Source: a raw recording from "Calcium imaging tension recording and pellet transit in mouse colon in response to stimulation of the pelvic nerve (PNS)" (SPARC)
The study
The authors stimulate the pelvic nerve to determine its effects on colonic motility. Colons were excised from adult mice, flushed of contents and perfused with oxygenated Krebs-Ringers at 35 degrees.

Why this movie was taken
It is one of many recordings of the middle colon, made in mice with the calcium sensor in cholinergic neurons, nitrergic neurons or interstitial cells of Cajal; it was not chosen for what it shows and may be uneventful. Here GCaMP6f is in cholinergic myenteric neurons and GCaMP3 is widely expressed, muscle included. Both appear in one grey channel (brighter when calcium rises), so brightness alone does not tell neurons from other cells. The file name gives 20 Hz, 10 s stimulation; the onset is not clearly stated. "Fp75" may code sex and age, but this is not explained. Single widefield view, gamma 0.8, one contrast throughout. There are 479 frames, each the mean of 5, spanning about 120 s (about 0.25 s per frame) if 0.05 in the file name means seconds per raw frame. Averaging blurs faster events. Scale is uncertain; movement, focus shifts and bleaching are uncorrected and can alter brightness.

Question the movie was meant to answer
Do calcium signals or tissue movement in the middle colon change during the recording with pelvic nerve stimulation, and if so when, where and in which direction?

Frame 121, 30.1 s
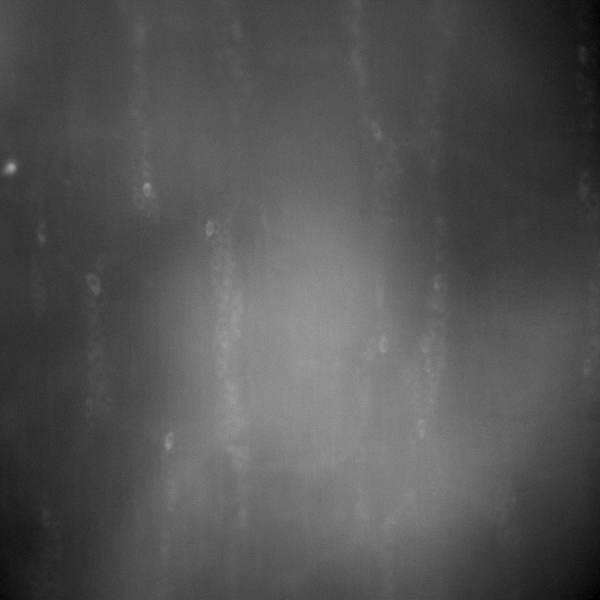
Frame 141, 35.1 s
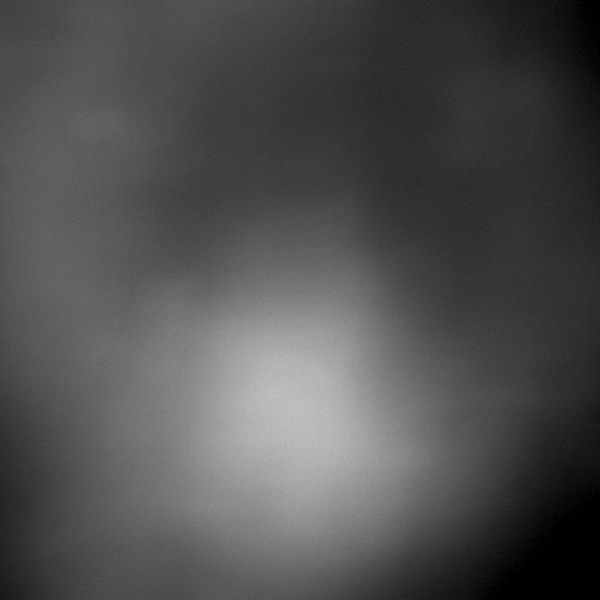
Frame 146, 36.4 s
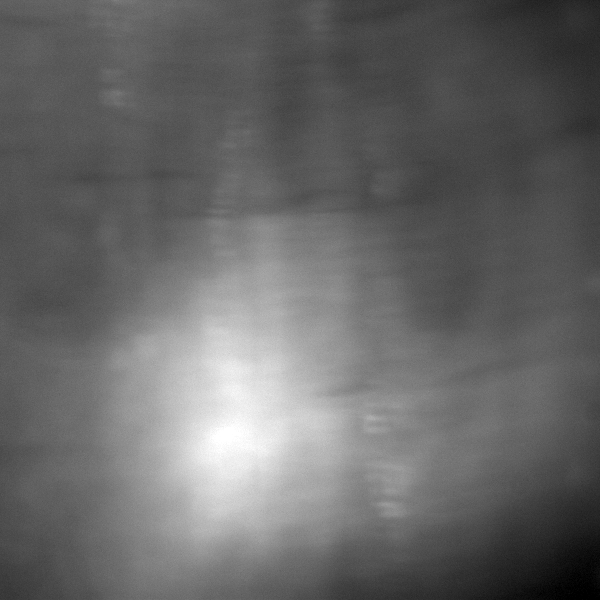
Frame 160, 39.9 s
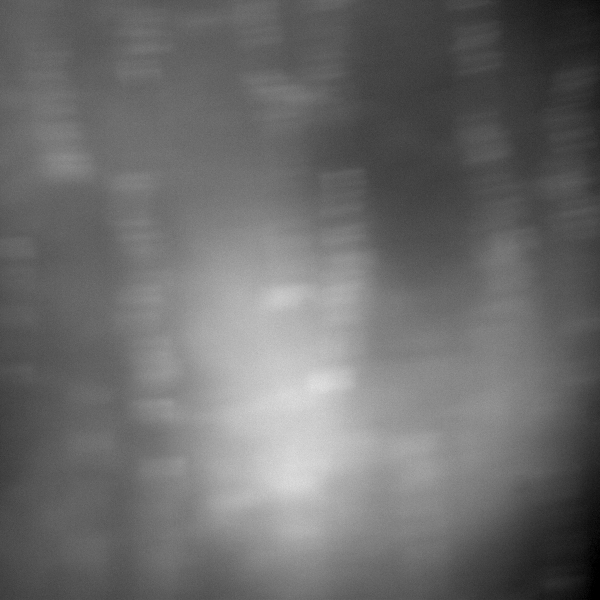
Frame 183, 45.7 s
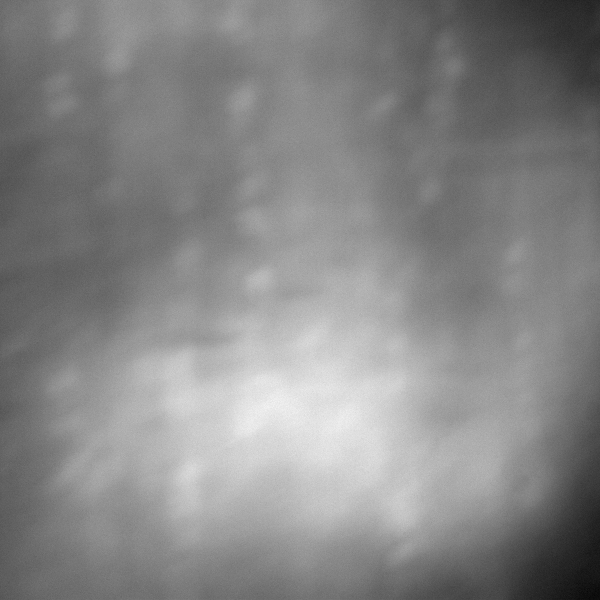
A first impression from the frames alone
The cholinergic plexus fires together several seconds before the main muscle calcium jump. Frames: at 40.9 s almost every ganglion is bright along its length while the general glow is falling. Cells are still bright at 44.4 s, and the field-wide signal jumps only at about 44.9 s. Knowledge: cholinergic transmission to gut muscle normally takes well under a second or two. Inference: the plexus may fire first in a mode dominated by inhibition or confined to interneurons, or muscle may be held back until inhibition ends. The delay is the least expected part of the sequence.

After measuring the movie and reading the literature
Gut neurons stay bright while muscle goes quiet
In four of four recordings of mouse colon with pelvic nerve stimulation, the muscle glow rose twice and dipped in between, and cholinergic nerve clusters were still bright for at least part of that dip, so the first reader's 'nerves first, muscle later' order does not hold.

What could not be tested comes first: the stimulus is not marked, neurons and muscle share one grey channel, and there are no drugs. Why the muscle rests, and whether bright neurons are still firing, therefore remain open.

The first reader saw something real but started the story too late. At 40.7-42.4 s almost every ganglion in view is bright while the glow fades. Fine contrast is over three times the in-focus baseline, and a coarser measure is over twice its baseline maximum. Refocusing alone cannot explain this, although the peak coincides with a turning point in sideways movement.

The order fails. A field-wide rise at 36.2-39 s comes before the display, with striated tissue and some bright somata. It carries field-wide flashes, probably muscle action potentials, which are absent in 2 of 2 nitrergic-neuron movies that lack muscle GCaMP3. Large flashes stop for 5.8 s and resume at 44.7-44.9 s. Tissue between ganglia returns to 0.98 of baseline while the ganglion is at 1.3-1.45.

All 4 movies of this genotype show two rises with bright ganglia in the dip. In 3 of 3 movies tracked, tissue between ganglia reached baseline or below while the ganglion stayed brighter. A pause of several seconds without large flashes occurs in only 2 of 4; one movie has brief pauses and one keeps flashing. Small flicker above baseline persists in the pauses. In 2 of 3 tracked movies the ganglion signal declines, as slow decay would give; in the best focused it stays flat or rises.

No lead of seconds by neurons over muscle was measured, but this is weak: tissue was out of focus just before the first rise. The paper using this preparation reports early cholinergic responses within 1 s of PNS, before movement, which these movies neither show nor exclude. Its Methods put PNS at 30-40 s of each video. If so here, the first rise begins during stimulation and the second follows its end by 2-5 s.

Averaging five raw frames produces the repeated cell copies and may alias the flashes, but it cannot make a slow dip. Frame-wide movement changes which ganglia are seen.

The nearest paper, PMC11937701, has an initial movement followed by the main contraction; muscle calcium falling back between them under PNS, with ganglia bright, was not in the parts I read. Inhibition holding muscle despite active excitatory neurons is known (PMC8355373). In 1 of 2 nitrergic movies some neurons brighten at about 38-48 s, which is suggestive only. This is a new instance of a known arrangement.

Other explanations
1. First reader's reading, plexus first and muscle seconds later (about 7%). For: the delay to the main jump is real, and the paper says early cholinergic neurons respond within 1 s of PNS, before movement. Against: muscle glow rises at 36 s, before the display. Measured onsets: ganglion band leads muscle by 0.25 s (one frame) in 22_0606, is within 0.25 s in 22_0603, and follows muscle by 2.5 s in 22_0602. These onsets are weak evidence, because tissue was defocused just before; main's 35.4 s ganglion onset is defocused glow.
2. Refocusing alone (about 7%). For: sharpness peaks when x-displacement turns round, so the 41.4 s peak time is set partly by motion. Against: baseline was in focus with half the contrast or less.
3. Active inhibition of muscle in the pause (about 35%, compatible with the best explanation). For: some nNOS neurons are brighter at about 38-48 s in 1 of 2 nNOS movies (22_0527). Against: the other (22_0526) is equivocal; different mice; no block; the paper says about half of nitrergic neurons switch off and the 'on' group starts with circular muscle.
4. Slow indicator decay after the first bout, or firing limited to interneurons or sensory neurons (about 40%, compatible). For: declining ganglion signal in 2 of 3 tracked. Against decay alone: 22_0602 stays flat or rises, 1.42 to 1.64.
5. Rebound after the stimulus ends (about 30%, compatible): second rise 2-5 s after the inferred 40 s end, 4 of 4. Untested.
6. Averaging: flashes near 2 Hz sampled at about 4 frames per second can fade by aliasing, making a false flash-free gap. Against: slow mean glow, which cannot alias this way, dips too.

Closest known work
Nearest: PMC11937701 (opened): same preparation and stimulus. Same: early cholinergic response, initial movement, then main contraction. Left as new: muscle calcium falling to near rest between two episodes under PNS while ganglia are still bright; its account of spontaneous contractions has longitudinal muscle calcium continuing.
PMC8355373 (opened): mouse colon electrophysiology; excitatory and inhibitory motor neurons are active together well ahead of the contraction, and inhibition delays muscle action potentials; L-NOARG removes the delay. Same: active plexus with muscle held quiet. Different: fluid distension, no pelvic nerve, no neuronal calcium.
PMC4639702 (opened): GCaMP3 in colonic neurons and glia; ganglion activity builds over 3-4 s in the initial phase of a motor complex. Different: no muscle pause with an active plexus in the passages read.
Koh et al. 2022, inhibition-driven post-stimulus responses: title only, from a reference list, not opened; a search did not retrieve it.

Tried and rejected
Global sharpness as a clock for firing: its peak sits at the turning point of movement. Main-movie ganglion band onset (35.4 s): defocused glow in frames 140-144. Texture direction to assign the first episode to a muscle layer: inconclusive, since motion blur hides one direction. ROI tracking before 39.7 s in main and after 43.4 s in 22_0606: cells left the field, so no ganglion was followed through both bouts there. A flash-free pause as a general feature: fails in 22_0602 (brief) and 22_0603 (absent). nNOS movies to time inhibition: different mice and focus changes. Saturation: at most 118 of 360,000 pixels in the 40-44.7 s gap, but about 4,500 at 38.2-38.4 s, so the first bout's core is clipped and its height underestimated. Averaging of 5 raw frames gives the repeated copies of cells in frames 160-164 and limits flash timing; it cannot make a dip lasting seconds.

